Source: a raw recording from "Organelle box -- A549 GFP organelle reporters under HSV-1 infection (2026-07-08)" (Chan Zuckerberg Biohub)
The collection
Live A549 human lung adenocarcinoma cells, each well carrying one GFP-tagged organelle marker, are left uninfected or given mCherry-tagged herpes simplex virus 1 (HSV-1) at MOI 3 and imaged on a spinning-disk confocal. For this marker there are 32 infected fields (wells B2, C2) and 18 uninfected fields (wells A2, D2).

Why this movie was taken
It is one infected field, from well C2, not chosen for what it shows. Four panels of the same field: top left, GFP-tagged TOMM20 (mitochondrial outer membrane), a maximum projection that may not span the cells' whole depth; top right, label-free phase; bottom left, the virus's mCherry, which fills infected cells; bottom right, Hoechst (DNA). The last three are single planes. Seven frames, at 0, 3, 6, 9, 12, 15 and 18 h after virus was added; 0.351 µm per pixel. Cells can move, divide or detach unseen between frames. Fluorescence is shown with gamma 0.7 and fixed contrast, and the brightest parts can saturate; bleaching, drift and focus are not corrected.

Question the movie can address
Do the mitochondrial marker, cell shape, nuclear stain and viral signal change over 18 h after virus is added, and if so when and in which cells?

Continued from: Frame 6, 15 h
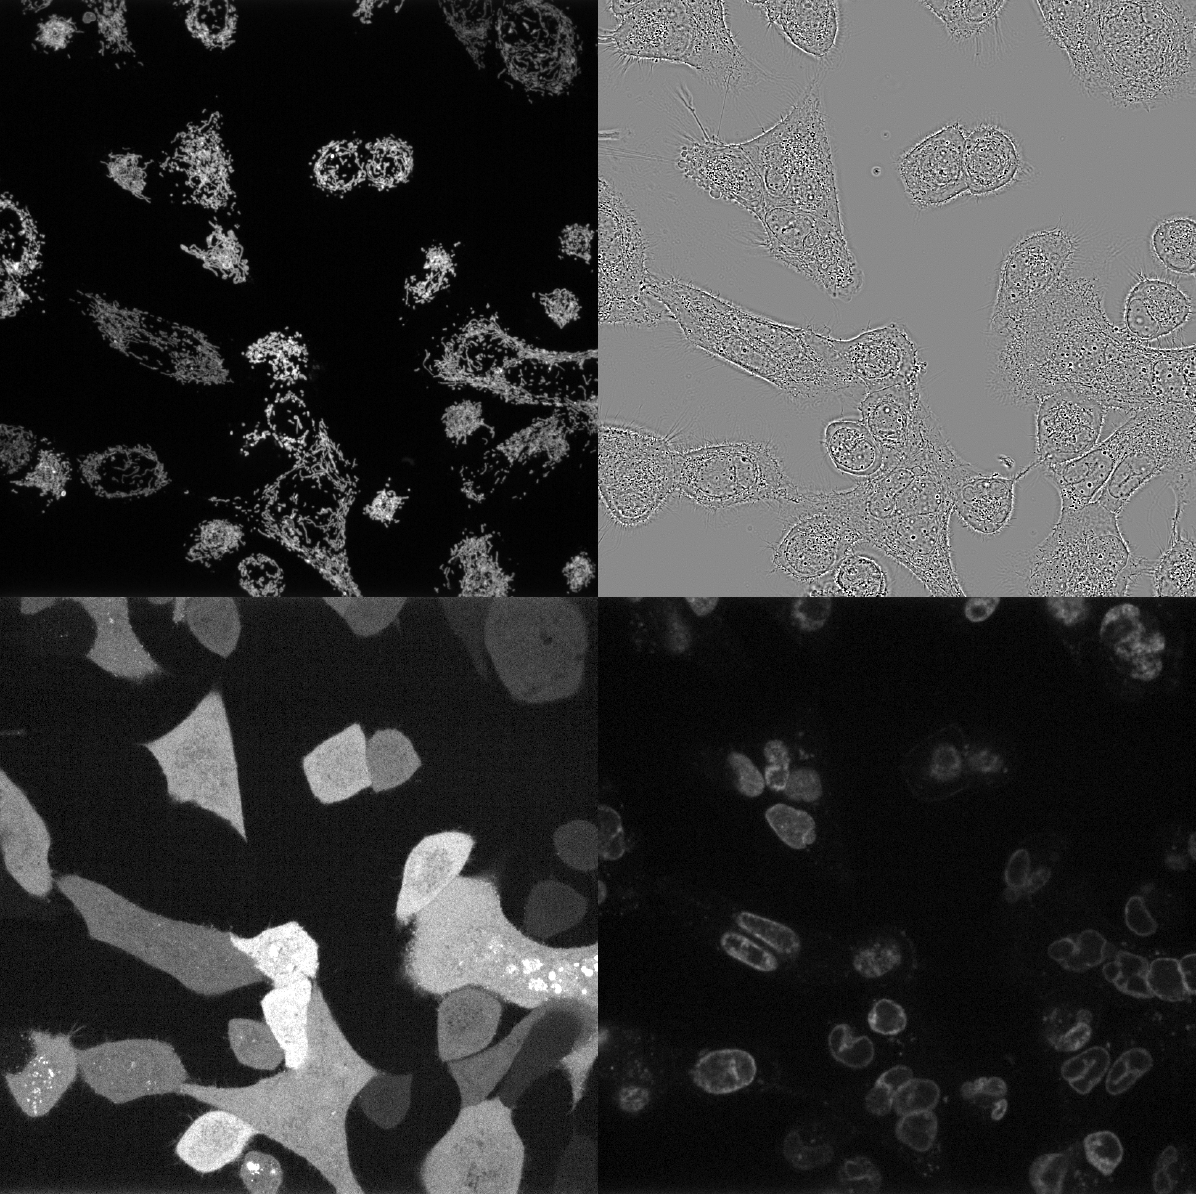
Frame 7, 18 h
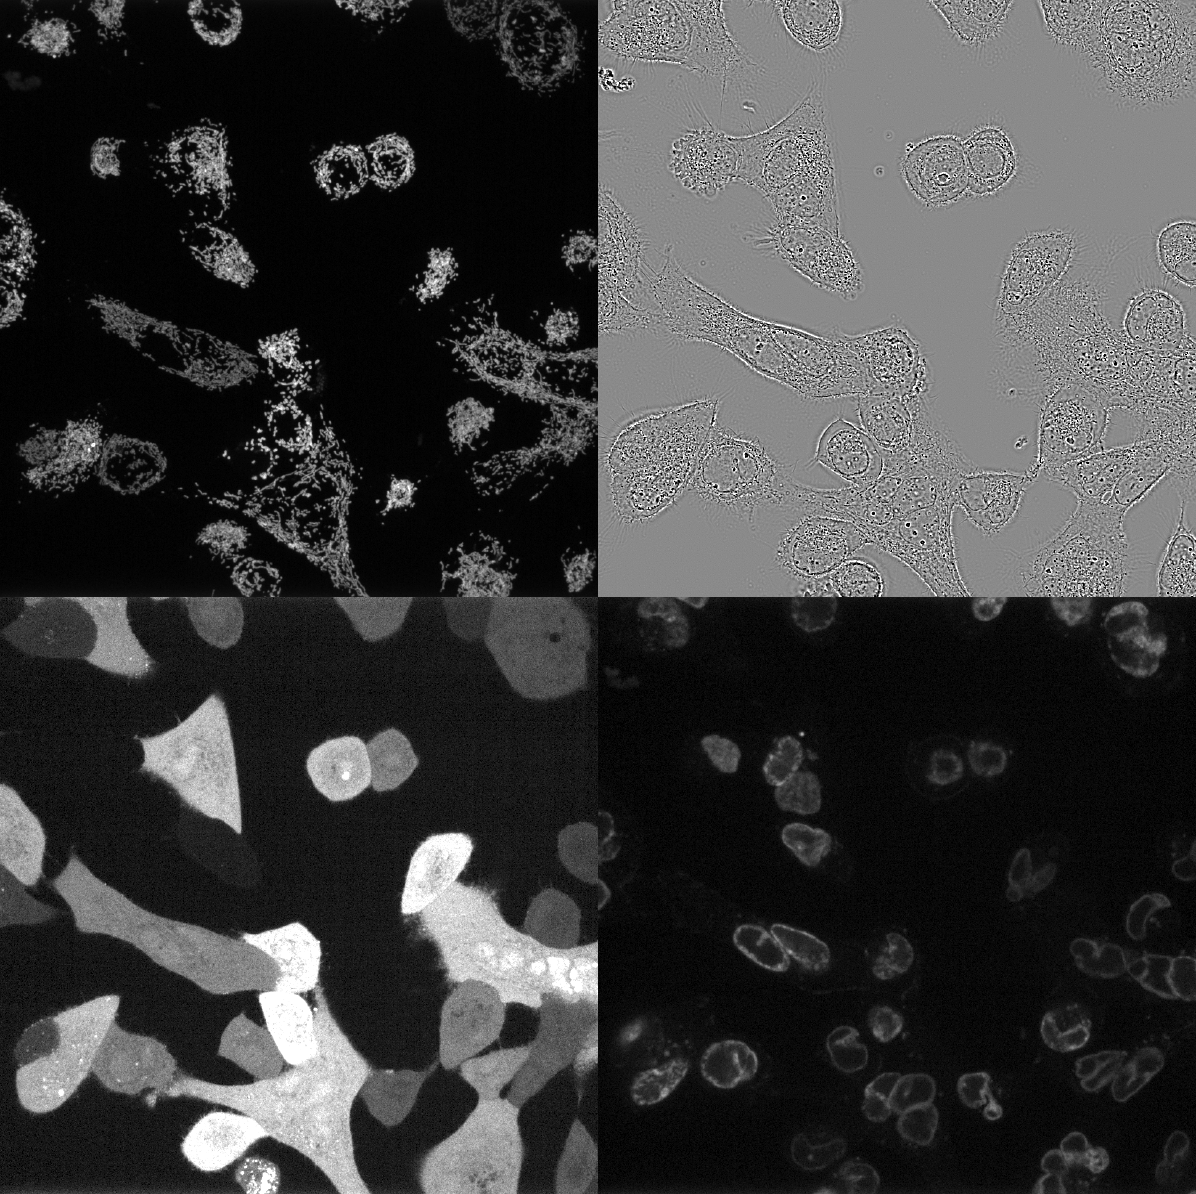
Viral expression has now reached almost every cell, but the cells' responses remain uneven. In the upper-left island, the lower cell whose mitochondria clumped at 12 h is newly faintly mCherry-positive, and its nucleus, textured until 15 h, now has a chromatin rim around a dark interior. Early infection therefore becomes a likelier cause of that clumping, although its network has since partly reopened. Its left neighbour has no clear mCherry and keeps a textured nucleus as it rounds around a compact crescent of mitochondria. In the triangular cell, the lobed nucleus that already held a dark space at 9 h is now broadly rimmed, while a second nucleus beside it stays more even, so nuclei in apparently one cell need not change together.

In the mid-right fused body, the bright mCherry bodies fill chromatin-poor interiors within the Hoechst rims, which supports nuclear accumulation, although single planes cannot exclude material lying above or below. One isolated-pair cell gains a similar bright spot inside its ring of chromatin, and the pair keeps its boundary.

The broad multinucleate cell keeps a few long mitochondria along its edges, but its network continues to shorten, from a mean of about 9 µm per connected piece at 15 h to about 7 µm. A granular mCherry cell at lower left has respread. At 18 h most infected cells remain attached, without clear widespread lysis.

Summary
HSV-1 takes over the nucleus to copy its DNA, while the host cell's mitochondria and shape change around it. At 0–3 h A549 cells lie mostly flat with perinuclear mitochondrial threads; one cell rounds up, apparently for mitosis, and one island-edge cell shows a bare trace of mCherry at 3 h. By 6 h, mCherry is clear in that cell and faint in a few others, while several nuclei show a chromatin rim around dark spaces, consistent with viral replication compartments. At 9 h, expression and rimmed nuclei are widespread. By 15–18 h, most cells are positive, at very different levels.

Mitochondria lengthen across most of the field to a peak at 6 h, then shorten through 18 h, with exceptions: the bright island-edge group is granular by 6 h, and the broad multinucleate cell keeps long threads until about 12 h, then shortens steadily. Islands loosen and many cells retract or round, some respread, and several probably merge. Most stay attached at 18 h, without clear widespread lysis.

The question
Largely yes for viral signal, nuclei and shape. mCherry rises from 3–6 h through 18 h. Rimmed nuclei appear from 6 h, mainly in cells that are positive or later become so; by 18 h about 70% of the measurable nuclei score as rimmed here, about half in two other infected fields, and 14–20% in three uninfected ones, though the score varies with focus. Cells cover 69% of the field at 0 h and 56% at 18 h, while uninfected cells spread from 71–83% to 96–97%; the 3 h rounding was mitotic. Mitochondria lengthen by 6–9 h in three infected fields (from about 6.3–6.9 to 8.9–9.9 µm per connected piece) with no comparable rise in uninfected ones, as reported in infected fibroblasts [PMC11045090]. The later shortening is not specific, because uninfected cells end equally short. Hoechst falls by about two thirds in infected and 42–48% in uninfected fields, so bleaching or dye loss explains part of it; the fall in TOMM20 (about 30% against 21–36%) cannot be separated from bleaching. Only a few fields were compared.

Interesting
1. Infected cells may fuse. The spindle-shaped island-edge cell joins a binucleate neighbour by 9 h, adding its nucleus and roughly its TOMM20 content; the mid-left neighbours share one body and even mCherry by 12 h, as do two upper-right cells; the isolated pair stays separate. Viral glycoproteins could drive this. I am moderately confident; three-hour gaps and overlap leave doubt. Membrane labelling, faster imaging and a fusion-blocking glycoprotein B or H mutant would test it.

2. Nuclear change may precede visible reporter. At 6 h, the rounded island-edge cell with little or no mCherry already has a rimmed nucleus, and it is positive by 9 h; at 9 h an upper-left nucleus has a dark space while its cell has no detectable mCherry, and that cell is positive by 12 h. Reporter timing or maturation could cause the lag. I am moderately confident; ICP4 or ICP8 staining could establish the order.

3. mCherry concentrates within nuclei of the mid-right multinucleate body. Grains overlie nuclei at 9 h, and from 12 h most of the bright bodies lie inside the Hoechst rims, filling chromatin-poor spaces; one isolated-pair nucleus gains such a spot at 18 h. Viral compartments or protein aggregates within them could explain this. My confidence in the nuclear position is moderate, in its nature low; z-stacks with lamin, capsid and ICP8 labels would discriminate.

